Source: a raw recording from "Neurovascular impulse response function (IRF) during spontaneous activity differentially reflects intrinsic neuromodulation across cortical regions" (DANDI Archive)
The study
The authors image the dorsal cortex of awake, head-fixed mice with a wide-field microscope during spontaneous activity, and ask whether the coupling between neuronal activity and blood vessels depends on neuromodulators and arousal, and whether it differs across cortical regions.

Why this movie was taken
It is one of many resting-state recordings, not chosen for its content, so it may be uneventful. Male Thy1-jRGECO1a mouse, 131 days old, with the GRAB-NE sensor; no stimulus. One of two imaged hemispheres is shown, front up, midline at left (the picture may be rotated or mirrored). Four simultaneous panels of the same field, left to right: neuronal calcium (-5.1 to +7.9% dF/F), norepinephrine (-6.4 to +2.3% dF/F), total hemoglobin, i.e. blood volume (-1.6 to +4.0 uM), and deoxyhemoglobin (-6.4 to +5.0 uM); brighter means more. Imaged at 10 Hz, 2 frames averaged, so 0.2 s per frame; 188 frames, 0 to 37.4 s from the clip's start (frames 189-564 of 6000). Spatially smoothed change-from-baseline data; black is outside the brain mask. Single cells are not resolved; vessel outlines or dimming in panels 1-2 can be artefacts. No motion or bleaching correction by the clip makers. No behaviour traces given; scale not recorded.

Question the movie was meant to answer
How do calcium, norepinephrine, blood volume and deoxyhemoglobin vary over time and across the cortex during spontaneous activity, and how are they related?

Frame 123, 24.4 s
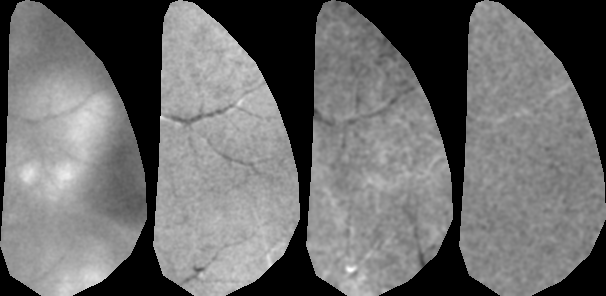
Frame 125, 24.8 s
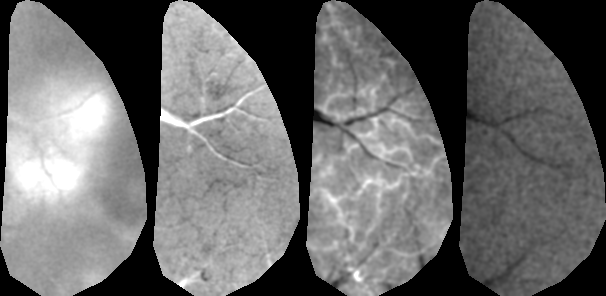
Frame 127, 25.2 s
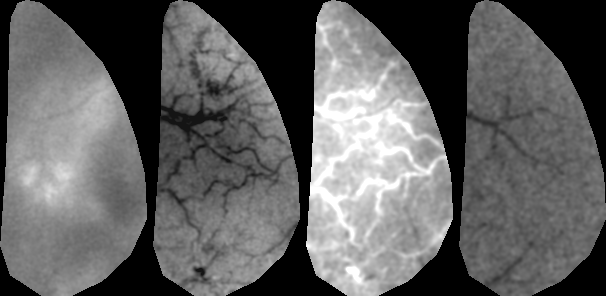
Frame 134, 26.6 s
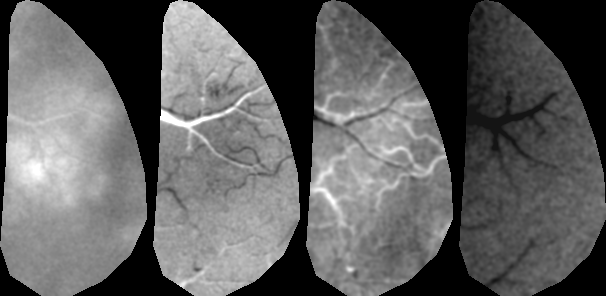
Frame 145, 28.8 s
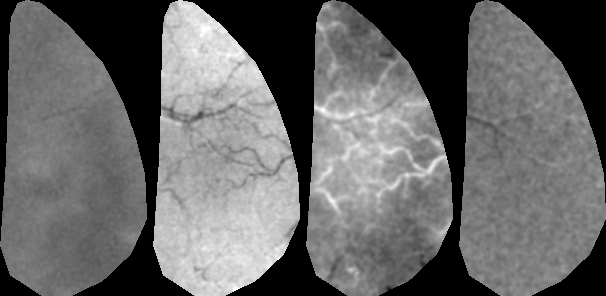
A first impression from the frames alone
The strongest neuronal burst gets a weaker vascular response than the burst before it. Seen: the burst starting at 24.0 s is followed by the largest arterial filling of the clip (25.2 to 25.6 s). The arteries then narrow through 26.6 s while neurons are already firing again. The third burst (26.0 to 28.4 s) is longer and more intense in calcium, yet at 28.8 to 29.4 s the mesh is thinner and dimmer than at 25.6 s. Known: closely spaced responses often summate sublinearly, and norepinephrine can constrict vessels. Inference: the gain of coupling fell within about 3 s, through vessels already near maximal dilation, a constrictor signal, or a second-burst response that was mostly a global arousal event. This bears on the study's question of state-dependent coupling.

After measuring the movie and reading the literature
Cortex-wide drop shrinks a later blood response
In one recording, a second and stronger burst of brain activity was followed by only about half the rise in blood volume, and the loss was about the same everywhere in the imaged cortex rather than a weaker local response in active areas; why is not known.

First, what is missing. There are no pupil, movement or breathing traces for this clip, the full recording was not available, and the one test of norepinephrine as cause came out against it. The cause therefore stays open.

The observation holds for its one burst pair. The second calcium burst was longer and slightly stronger (11.2 vs 6.4 %·s; more calcium in 38 of 39 blocks), yet blood volume rose 2.01 uM after the first and 1.05 uM around the second, lower in 39 of 39 blocks. Clipping hides part of the effect. Arteries are dimmer, but hardly measurably thinner.

That coupling gain fell is not what the pixels suggest. If active tissue responded less per unit of activity, blood volume plotted against calcium across the cortex should flatten. On unclipped pixels the slope stayed (0.25 to 0.23 uM per %) while the intercept fell from +0.77 to -0.17; none of 29 overlapping surrogate windows did this. A vessel ceiling is unlikely, since volume fell while neurons became more active. With one common rule, 5 of 5 sustained events in norepinephrine-sensor movies, from two mice, kept the slope within 0.02 and lost 0.38 to 0.94 uM of offset. Against this: windows were chosen after seeing traces, other window choices let the slope move, and 0 of 4 events in an acetylcholine-sensor mouse reproduced it, there with weak slopes. In three events whose calcium decayed the test did not apply.

The offset tracks the norepinephrine panel, which fits the dataset's abstract. But the relation has almost no lag, and the unlagged signal beats a delayed one in all six movies, including the acetylcholine one, as leftover hemoglobin absorption would. Vein edges shift during the second burst, so movement, with breathing or venous changes, may contribute. A uniform optical shift is not excluded.

A linear account also survives. One kernel per block gives no offset fall, but adding a cortex-wide linear calcium term reproduces 0.62 of the 0.94 uM, and a mean-trace kernel with undershoot predicts ratio 0.57 against 0.52. No change of state is strictly required. Oxygenation was less reduced than volume: mean deoxyhemoglobin change was 93% as large, mean oxyhemoglobin 76%, and deoxyhemoglobin had largely recovered by 28.4-29.4 s.

The closest paper opened, PMC9010417, shows that apparent response changes with locomotion are largely an additive background. What may be new is the slope-versus-offset split within one bout. The source paper could not be opened, so it may already be there.

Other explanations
1. Linear, calcium-locked response with undershoot (about 35%; can be the same thing as the offset, without any state change). For: a mean-trace kernel fitted before 26.4 s predicts ratio 0.57 vs 0.52 observed; two linear kernels (local plus cortex-wide calcium) give slope 0.25 -> 0.27 and intercept +0.37 -> -0.25, i.e. 0.62 of the 0.94 uM fall. Against: non-negative kernel predicts 1.15; a single kernel per block gives no fall; calcium-only kernels from other clips fit poorly (r 0.40-0.48).
2. Loss of local gain (about 10%). Slope change -0.02 on unclipped pixels; up to about 20% loss not excluded.
3. Dilation ceiling (about 5%). HbT falls while calcium rises, rather than holding a plateau.
4. Systemic, respiratory, dural or pressure change with movement (about 35% as contributor). For: vein-edge shift; front-medial HbR fall to -7.5 uM. Against: no trace to test it.
5. Processing or motion artefact producing the offset (about 10%). A uniform HbT shift could come from a focus, height or light change. Clipping acts the other way. Averaging 2 frames, 1.5 px smoothing and the 37 s excerpt cannot create a 2-3 s, 39/39-block difference, but excerpting leaves one event and a baseline chosen from 2.5 s. Calcium may carry residual hemoglobin absorption; not tested.

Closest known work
Nearest source text: dandiset 001211 record (opened), same data: calcium-only kernel fails in high arousal, calcium + NE works. Left as new: within one bout, the across-cortex calcium-HbT slope is kept while the offset falls.
Nearest paper opened: PMC9010417 (passages). Locomotion timing changes whisker-evoked HbT; most differences vanish on subtracting spontaneous-locomotion trials. Same: apparent response change is an additive background. Differs: stimulus, no calcium or NE.
PMC6893036 (passages): locomotion raises oxygenation globally through respiration; frontal volume unchanged or slightly down. Same: volume and oxygenation dissociate. Differs: no burst pairs.
PMC11931294 (passages): early HbT decrease in draining and meningeal veins at locomotion. Differs: venous, early.
PMC10371106 (passages): removing noradrenergic fibres has mixed effects on hyperemia. Differs: two-photon, whisker.
PMC12516802 (passages): review, NE constriction may concentrate flow in active areas.
PMC11177117 (passages): comparable imaging method and hemoglobin contamination of green sensors.
PMC13057424 (search abstract only): nonlinear BOLD in monkey.

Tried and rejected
Saturation as cause: unclipped pixels give the same effect. Vessel ceiling: HbT falls instead of plateauing. Regional shift of the second burst: calcium up in 38/39, HbT down in 39/39. Artery thinning: about 0.5 px. Kernel transfer from other clips: calcium-only too poor to decide; adding NE gives r 0.85 and ratio 0.36-0.42 but zero-lag contamination weakens it. Measuring the second response from 25.4-26 s: dominated by decay of the first, slopes near zero or slightly negative, not interpretable. Whole-mask early/late HbT in 9 events: mixed, e.g. rec_16124000 -0.10 -> -0.02 and rec_16124010 -0.27 -> -0.23. My earlier statements that rec_16124028 lacks the pattern and that rec_16124000 could not be tested were both replaced by a check.

